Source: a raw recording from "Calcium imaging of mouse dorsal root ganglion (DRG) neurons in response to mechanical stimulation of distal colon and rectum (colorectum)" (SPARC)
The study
The authors record from DRGs (T12 to S1) kept alive ex vivo and still connected to the colorectum, to characterise how colorectal sensory neurons respond to mechanical and chemical stimuli and where they lie. VGLUT2 sensory neurons express the calcium sensor GCaMP6f (brighter when calcium rises).

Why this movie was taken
It is one of many recordings, not selected for what it shows. It is an S1 ganglion of a zymosan-group mouse; the record does not explain the group. Judging from the file name, the stimulus is probably graded colorectal distension (15 to 60 mmHg); onset times are not recorded. Only a small share of a ganglion's neurons serve the colon. Left: widefield fluorescence, reduced in size. Right: the same field, aligned, showing each spot's rise over its baseline relative to its surroundings (black none, white 7%), lightly smoothed in space and time. It hides changes shared by the whole field; focus shifts, movement or debris can light it up, and rings or crescents during shifts are probably dust. The 175 frames are one in 7 of 1225, so brief events can be missed. No time stamps; complete recordings of this series last about 30 to 35 s. Scale unknown.

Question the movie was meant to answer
Do any neurons in this ganglion change their calcium signal during the recording, and if so which, when and for how long?

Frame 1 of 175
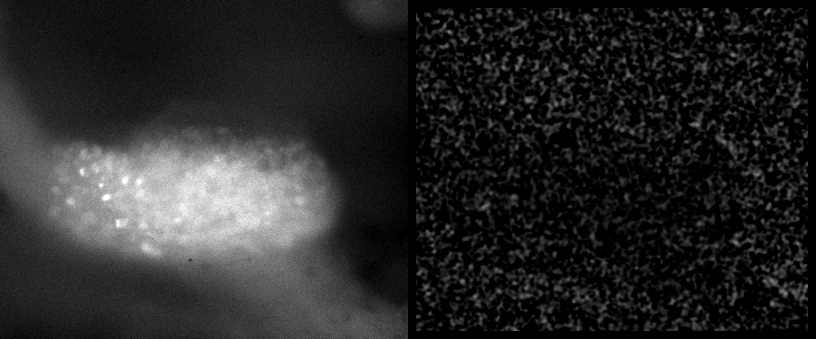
This is an S1 dorsal root ganglion, a packed cluster of sensory neuron bodies still wired to the colorectum, with pale nerve or root tissue running past both ends. Each neuron sends one axon that splits, one branch to the periphery and one to the spinal cord. When stretch opens mechanically gated channels in a colonic ending, spikes travel toward the cord and can also invade the cell body, where voltage-gated channels admit calcium and GCaMP6f brightens within a fraction of a second, then fades more slowly as calcium is cleared. Distension, if that is the stimulus here, should therefore light up only a few scattered cells, since most S1 neurons serve other targets. Zymosan, a yeast-wall irritant, is often used elsewhere to sensitise such afferents.

The ganglion now appears at rest: the rise map holds only fine speckle, weaker over the ganglion, with no distinct cell-sized spot. A handful of neurons near one end already glow strongly, but they are not rising, so their brightness probably reflects high sensor expression, a shallow position or chronically raised calcium, perhaps from damage. The diffuse glow elsewhere comes from neurons stacked out of focus, which could dilute a deep cell's response.

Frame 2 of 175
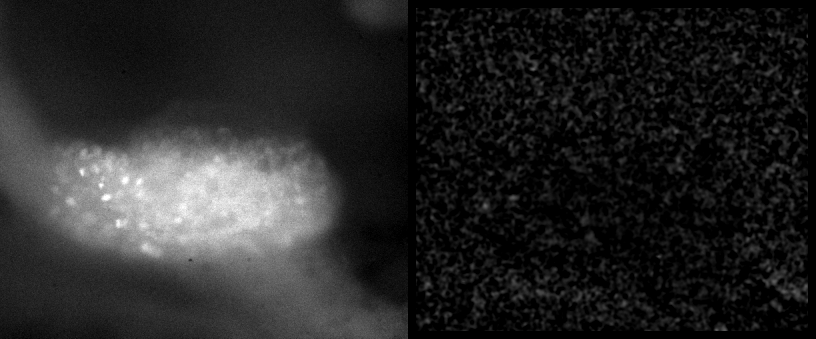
The ganglion's neurons still appear to be at rest. The speckle on the rise map reshuffles and dims slightly, as camera noise would, and no neuron brightens clearly above it. The strongly glowing cells near one end keep their brightness, so whatever sets their high GCaMP6f signal is steady over this fraction of a second.

Two very faint spots lie among those bright cells, but they are barely above the flicker. A small calcium rise is possible, yet a slight movement of such bright cells could leave the same trace. A spiking neuron should build up a compact, cell-sized signal over the next few frames, because the sensor's calcium signal usually outlasts the spikes. Until that happens, the quiet fits either a stimulus that has not started or one that has not recruited the neurons visible here.

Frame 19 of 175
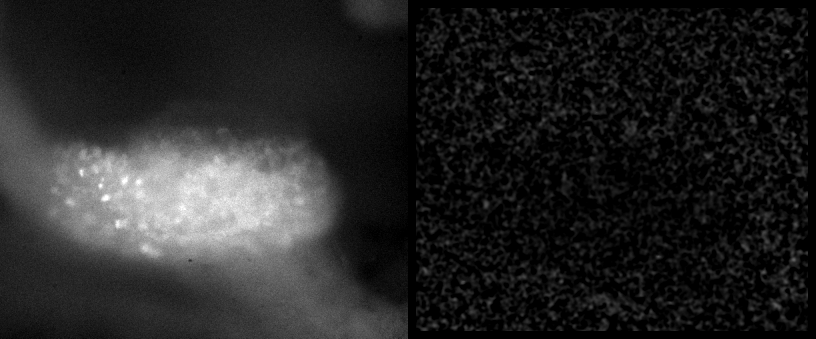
The ganglion's neurons stay mostly quiet over roughly 3 s, if this recording has the usual length. No cell body builds the strong, compact signal that a burst of spikes should leave in GCaMP6f, and the strongly glowing neurons hold their brightness.

One of the two faint spots among those bright cells stays slightly raised almost throughout, a little weaker by the end. Camera noise would not keep choosing one place, but a spike's calcium should rise and then be cleared within a second or two, and this signal does neither. A slight mismatch at the edge of a bright cell is the likelier cause, so I would not count it as a response.

A mid-ganglion spot is different: it rises barely above the speckle in the last second or so, by about 3%, and fades again within about 0.6 s. A spike or two in one neuron there is possible, though a trace this weak needs to recur before I trust it.

If distension has begun, it has not clearly recruited any of these neurons; colonic afferents with higher pressure thresholds could still join later.

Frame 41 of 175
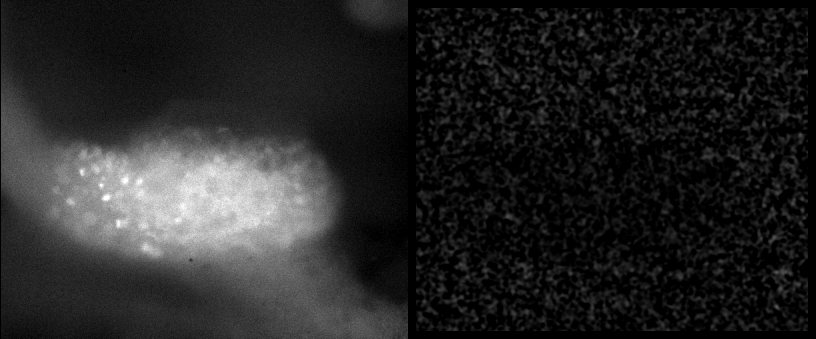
One mid-ganglion neuron probably fires a short bout in this interval, while the rest of the ganglion stays at rest. Its compact spot rises about 1.5 s in, stays up for more than a second, and sinks back into the speckle soon after, assuming the usual recording length. The cell body brightens by only about 3% in the direct fluorescence, but at the place where a fainter flicker showed before, and it persists over several consecutive moments, so noise explains it poorly. Intact DRG cell bodies usually gain more than 3% for a single action potential and recover in 1 to 2 s (PMC6513768), so one or a few spikes could suffice.

Among the strongly glowing cells, the faint spot noted earlier is still raised most of the time and is slowly fading. A spike's calcium would come and go, so a small mismatch at a bright cell's edge remains likelier there.

No neuron holds a large signal, as an afferent firing steadily under maintained stretch would. The bout could be spontaneous or answer a weak stimulus; nothing seen so far separates these.

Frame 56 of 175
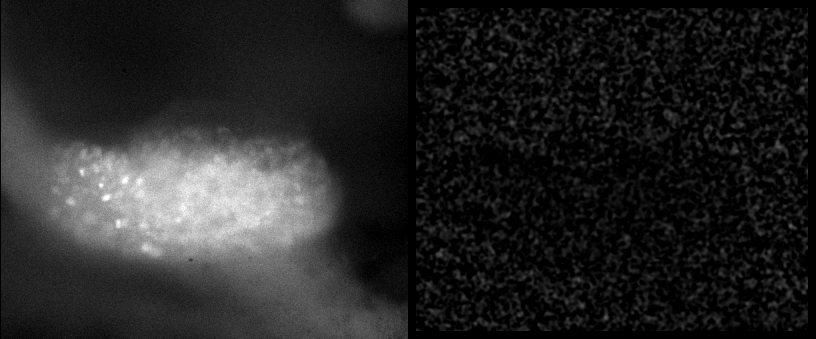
One neuron at the end with the strongly glowing cells has now produced a convincing calcium transient. It rises from the speckle within about 0.4 s to roughly 8% over its surroundings in the direct fluorescence, then is cleared over about another second, assuming the usual recording length. A fast rise and slower fade fit a short burst of spikes. This is a dimmer cell than its glowing neighbours and lies more than two cell widths from the steadily raised spot I noted before, so it is a different source.

The rise begins as the tissue slips by about a tenth of a cell's width against fixed dust specks. The slip then persists while the cell's signal fades, so displacement alone cannot make the transient. A stretch transmitted along the attached nerve could cause both, but that is a guess from one coincidence.

The mid-ganglion neuron also flickers, at two or three moments, exactly where it fired before, so it is probably admitting calcium again in small amounts. A spot at the upper edge near the far end shows for about half a second and remains unproven. By the end all are quiet again, and no neuron shows sustained firing.

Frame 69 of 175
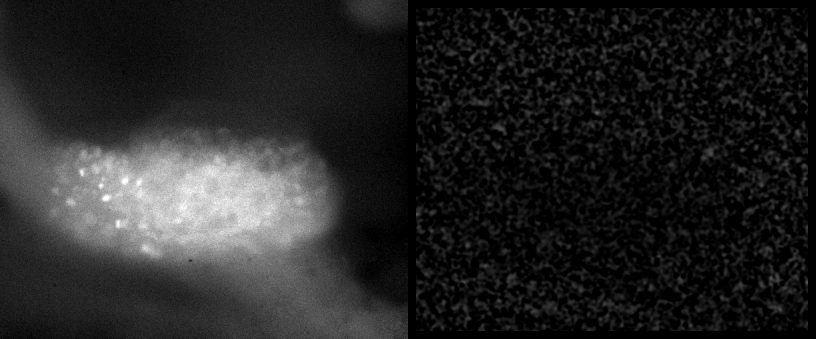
Two neurons now produce brief calcium transients almost together: the cell among the strongly glowing ones that fired before, and the mid-ganglion neuron. The mid-ganglion cell starts first and peaks about 0.2 s ahead of the other. Both are weaker roughly half a second after their peaks and lost soon after, assuming the usual recording length, which again fits a spike or short burst in each cell. Both fire exactly where they fired earlier, so these are repeat bouts of the same two neurons. A third, weaker spot, toward the lower middle of the ganglion, brightens with them for about half a second and may be another neuron.

Their near coincidence could be chance or a shared drive. The tissue is still displaced as they start and slips back to its former position as they fade. Fixed dust specks show this, but the bright cells nearby stay dark on the rise map, so movement does not explain the spots. A release of stretch, or fluctuation near its end, could have excited both endings, though the movie does not show the gut.

At the end, a faint patch at the far end's upper edge barely exceeds the flicker, at the place where one flashed earlier. No neuron holds raised calcium.

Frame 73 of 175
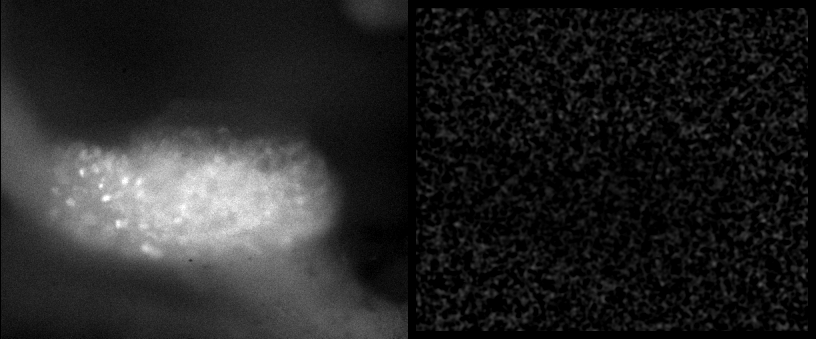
The ganglion's neurons settle back to quiet over roughly 0.7 s, assuming the usual recording length, and none starts a clear new calcium rise. The two that fired almost together do not fire again visibly, so neither has moved from short bouts into steady firing. The tissue also rests at its original position, so any stretch that displaced it has probably relaxed; quiet neurons are what that would predict, although chance could give the same pause.

I would upgrade the faint patch at the far end's upper edge slightly. It stays in one place, weakens in the next sampled moment, is a dim smudge in the one after, and is lost in the speckle by the end. It also lies where a spot flashed about 3 s earlier. Independent camera noise should reshuffle instead. A small calcium load being cleared from one neuron after a spike or two is therefore plausible, with a deep position perhaps diluting its signal. This edge is dim and noisy, so a slight tissue shift is not excluded, and I leave it as possible activity only.

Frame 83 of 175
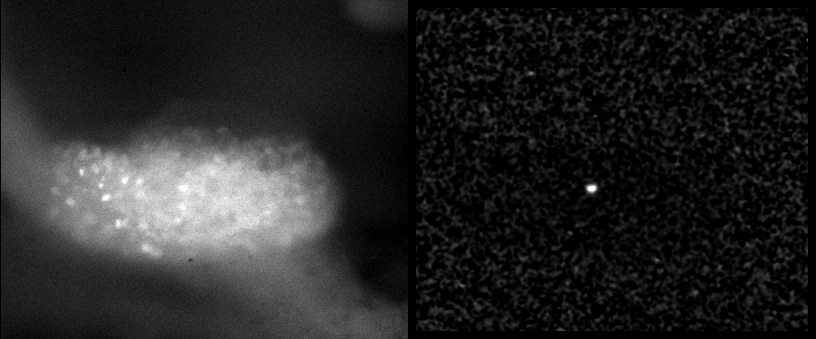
The mid-ganglion neuron is now building its largest calcium signal so far, probably because it is firing repeatedly. It emerges within about 0.4 s of the last note, then climbs for roughly another 1.5 s, assuming the usual recording length, to about 10% over its surroundings, and is still high at the end. Its cell body also stands out in the direct fluorescence, where it had blended into its neighbours. Its earlier bouts, at the same place, peaked at about 3% and faded quickly; a continued climb suggests that new spikes admit calcium faster than the cell clears it. In such cell bodies GCaMP6f signals begin to add up above about one spike every 2 s (PMC6513768).

The climb starts just as the tissue slips again, in the same direction as before but about half as far again. The slip is complete within about half a second and then holds, whereas the calcium keeps climbing, and the strongly glowing neurons stay dark on the rise map, so the signal is not displacement. A stronger distension pulling on the nerve and driving this afferent harder is a reasonable reading. A spontaneous burst or a bump to the dish remains possible.

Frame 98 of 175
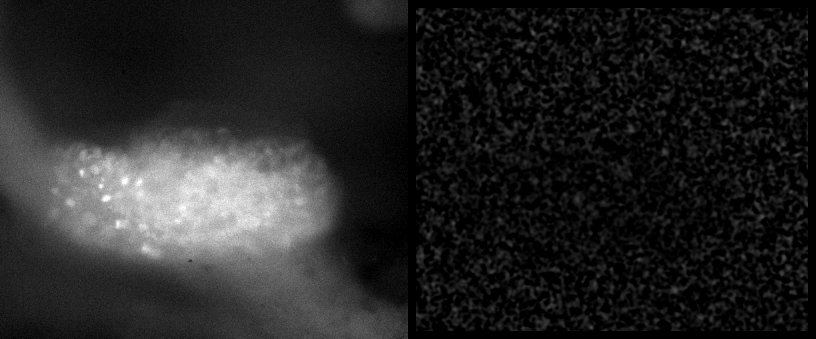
The mid-ganglion neuron slows or stops firing while the tissue is still displaced, so clearance now outpaces calcium entry. Its GCaMP6f signal peaks about 0.5 s into the interval, has fallen by half about 1.5 s in, and is close to the speckle by about 2.5 s, assuming the usual recording length. The cell body also blends back into its neighbours in the direct fluorescence, so the calcium really fell. The whole episode lasted roughly 4 s, which fits a train of spikes rather than one.

The tissue slips back only at the very end, about 2 s after the fall began. If the slip reports maintained distension, the afferent adapted to the stretch rather than falling silent because the stretch ended. A spontaneous burst that simply ran out is not excluded.

As it fades, a second neuron nearer the far end fires. Its compact spot rises within about 0.4 s, gains about 5% in the direct fluorescence, and is cleared in under another second, the shape expected of one or a few spikes. It lies well away from the first cell, and its timing differs, so shared movement does not explain it. All are quiet at the end.

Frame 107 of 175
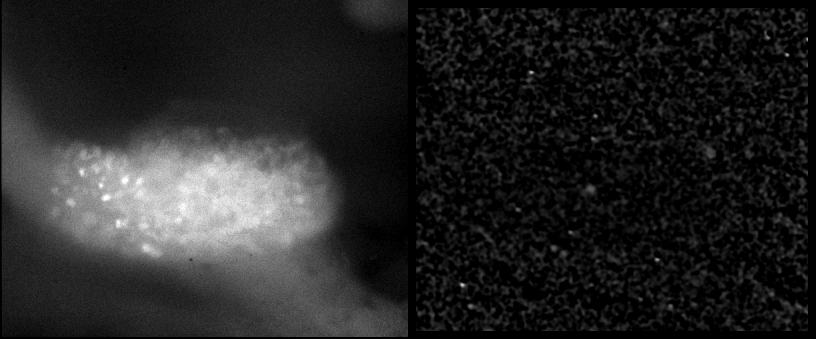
The ganglion's neurons stay quiet for roughly 1.5 s while the tissue rests at its original position, assuming the usual recording length, and then the tissue slips for a third time. The slip is the largest so far, about two and a half times the first, and the aligned view gains an empty margin. The sharp points that light up together, many beyond the ganglion, are fixed dust against which the tissue has moved, not calcium. A small spot at the edge of a strongly glowing border cell appears with them and is probably imperfect alignment.

Two softer, cell-sized spots are different. One is the mid-ganglion neuron, at the place where it fired before, so it is probably starting to fire again. The other, near the far end's upper edge, lies where faint spots have flashed earlier.

Three slips of growing size, the first two lasting nearly 5 s with pauses of roughly 1.5 s, resemble the 5 s pressure steps of published recordings from this kind of preparation (PMC6513768). Graded distension pulling on the attached nerve is therefore the likeliest cause, and the mid-ganglion neuron has been active in each. The pressure itself is not recorded.

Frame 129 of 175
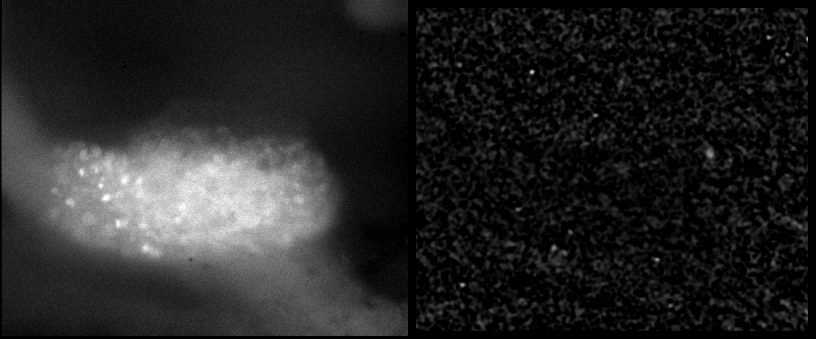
The mid-ganglion neuron answers the new slip only briefly, and the neuron near the far end then becomes the more active cell. The mid-ganglion signal peaks within about 0.3 s, far smaller than in its earlier train, and fades into the speckle within about 2 s, assuming the usual recording length, although the tissue stays displaced. Adaptation, or fatigue after the long train, could explain so short a response to what is probably a stronger stretch.

The far-end spot peaks at nearly the same moment, is dark within about 0.7 s, flickers weakly about 1.5 s later, then returns at the same place in the last second, clearer and more compact, and is still strong at the end. That persistence suggests a short burst or further spikes. A cell that goes dark and brightens again while the shift holds is unlikely to be tracking the shift.

The dust points stay lit throughout, as does the small spot on the border cell, which alignment probably causes. Faint streaks along the far end's outer edge arrive in the same period and could be the displaced edge itself, so I would not call them firing.

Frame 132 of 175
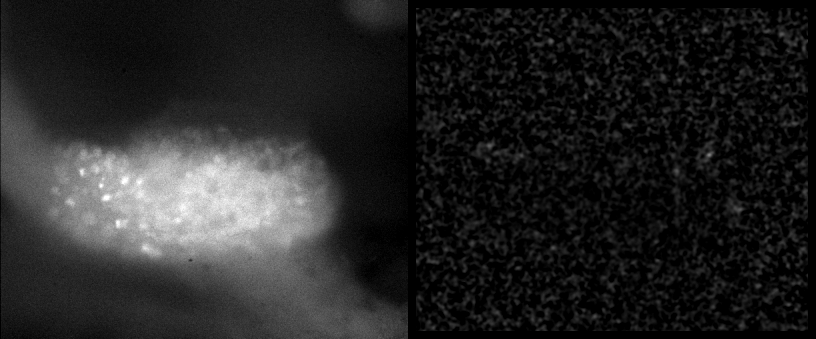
The preparation is moving back toward its earlier position, and the far-end neuron is probably clearing the calcium from its latest firing. Over roughly 0.5 s, assuming the usual recording length, the dust points and the empty margin fade together. The small spot on the strongly glowing border cell shrinks with them to a faint remnant, which supports poor alignment rather than firing there.

The far-end neuron's spot is still compact at the next sampled moment, then weakens over the following two. A rapid fall fits a short burst that has ended. Its fading coincides with the tissue's return, so movement could contribute, although this cell had gone dark and brightened while the shift persisted.

Two dim, diffuse patches appear in the last two moments, one at the upper edge of the end with the bright neurons and one near the far-end edge. They barely exceed the flicker and may come from the realignment, so I would not yet call either a response. The mid-ganglion neuron stays quiet.

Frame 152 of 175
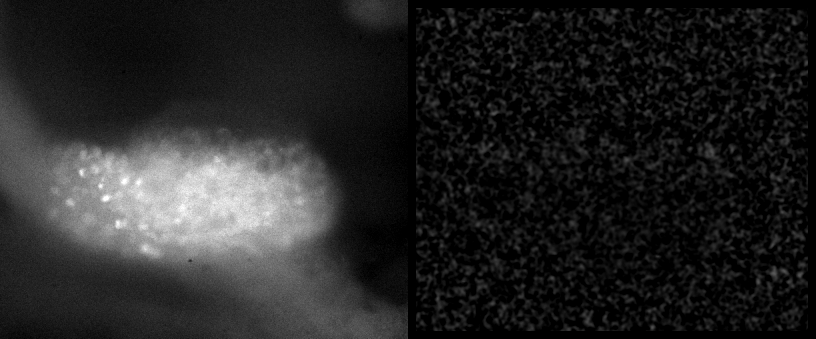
At least two neurons near the far end, and probably a third, now fire in separate bouts while the tissue stays at its original position. The faint far-end-edge patch becomes a clear, cell-sized spot within about 0.6 s of the last note, stays up until nearly 2 s, then fades to a remnant by about 3 s, assuming the usual recording length. It outlasted the tissue's return, so realignment does not explain it. Its plateau suggests several spikes, with calcium entry roughly matching clearance for a time.

A spot nearer mid-ganglion, barely visible before, peaks about 0.4 s in, gains about 5%, and is lost by about 1.3 s, fitting a short burst. The far-end neuron noted earlier goes quiet, then fires again near 1.8 s and fades over the next second or so.

Such staggered timing argues against one shared movement. The slip that probably marked the strongest stretch has already ended, so a maintained stretch is unlikely to be driving these cells. Release of the stretch, lingering after-discharge or spontaneous firing would fit better. The neuron that fired the long train stays silent. By the end only a doubtful smudge remains at the far-end neuron.

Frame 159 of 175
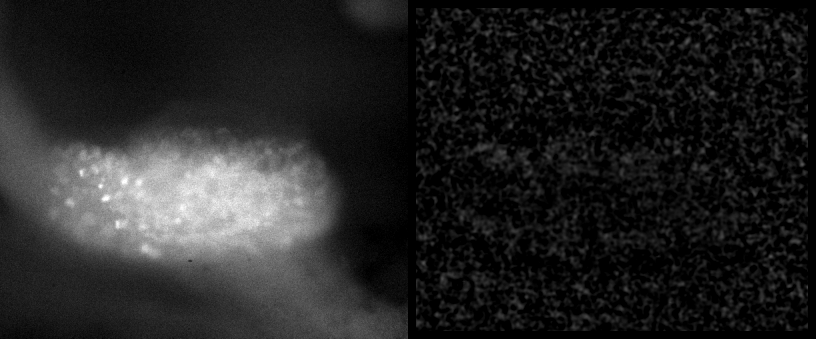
The far-end neuron probably fires once more, weakly, before falling quiet. The smudge I called doubtful firms into a small, compact spot within about 0.2 s, is weaker at the next sampled moment and is lost in the speckle by about 0.6 s, assuming the usual recording length. That brief signal fits one or a few spikes admitting a little calcium that the cell soon clears, so this neuron seems to fire in repeated short bouts rather than continuously.

Over the last half second or so, a faint, diffuse haze strengthens along the upper part of the ganglion, most clearly at the end with the bright neurons. It spans many cells without resolving into any one cell body. The whole view also dims suddenly near the end, by about 2% over the ganglion but 5 to 7% over the nerve and empty background. Calcium in neurons cannot darken empty background, so a loss of stray light or a focus change is likelier than many neurons firing together. The tissue has not slipped as it did before. The far-end-edge and mid-ganglion neurons show no new rise, so shared recruitment by stretch lacks support here.

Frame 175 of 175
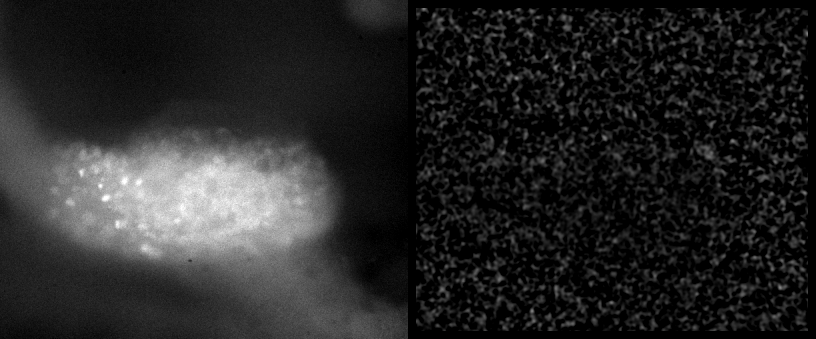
The ganglion ends mostly quiet, with no neuron firing strongly over roughly the last 3 s, assuming the usual recording length. The haze along its upper part lingers and then thins without resolving into cell bodies while the dimmed view slowly regains brightness, which still favours a light or focus change over shared firing.

The weak spot near the upper far-end edge is at the same place as the far-end neuron that fired in repeated bouts. It is up again for about 1.6 s early in the interval, is lost, and returns at the final moment. Another short bout is plausible, but the haze overlaps it, this edge is dim, and the speckle is stronger in the last frame, so I hold it loosely.

Overall, a few scattered neurons gave separate transients, as a small colonic supply predicts. One mid-ganglion neuron was active in each of the three periods when the tissue was displaced and fired a train of about 4 s in the second. If the growing displacements mark distension steps, it is the best candidate for a colorectal afferent here, though its weak early bouts came with no visible displacement. The far-end neurons fired mostly without that relation.

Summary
DRG neurons carry spikes from peripheral endings toward the cord. Spikes that invade the cell body open calcium channels, so GCaMP6f brightens, then fades as calcium is cleared. Times assume about 0.2 s per frame.

The ganglion was almost silent at first, with weak mid-ganglion bouts at about 3 and 6 s. The tissue then slipped and returned three times, each time farther: about 8 to 13 s, 14.5 to 19.5 s and 21 to 26 s. At the first slip a neuron among the strongly glowing cells fired, and near its end that neuron and the mid-ganglion one fired almost together. During the second the mid-ganglion neuron built a strong signal, then lost it before the tissue returned, and another cell fired briefly. In the third it answered only briefly. During the third slip and afterwards, two or three neurons near the far end gave separate bouts of about 0.5 to 3 s. The last 3 s were mostly quiet.

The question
Yes. One mid-ganglion neuron clearly changed: weakly around frames 14 to 17 and 27 to 33, in bouts between 42 and 63, strongly from 74 to about 95 (peak at 86, about 10%, roughly 4 s), and briefly at 106 to 111. These all share one place, so they are very probably one cell. A dimmer neuron among the strongly glowing cells fired at frames 41 to 47 and 59 to 64, one nearer the far end at 91 to 94, one at 132 to 137, and one at the far-end edge at about 130 to 150. A spot at the upper far-end edge came and went repeatedly (clearest at 107 to 109, 125 to 134 and 140 to 147). Events between sampled frames may be missed. Pressure was not recorded, but slips near 5 s long and growing in size resemble the 5 s distension steps, 15 to 60 mmHg, of published recordings from this kind of preparation (PMC6513768). Three slips rather than four were visible, so a first, weakest step may have moved the tissue too little to see.

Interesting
1. The train neuron was active in every slip, and its calcium fell about 2 s before the second slip ended. If slips mark distension, it is a stretch-sensitive afferent that adapts. Another recording from this ganglion shows slips at the same moments, and a cell at the matching place fires in them, strongest in the last. Confidence is good for the timing, moderate for the cause. A logged pressure trace and repeats in varied order would test it.

2. Two distant neurons rose nearly together at about 12 s, as the tissue was starting to return. Shared gut input is the simplest guess. Colitis also increases gap-junction coupling among satellite glia in mouse S1 ganglia (PMC4602093), so coupling is possible, but confidence is low for one coincidence. Count coincidences over long recordings, then block gap junctions or cut the nerve.

3. The far-end bouts were staggered and several came after the last slip had ended. They could be responses to release, after-discharge or spontaneous firing. Confidence is moderate for firing, low for the link. Compare recordings without distension, and vary how fast the pressure is released.

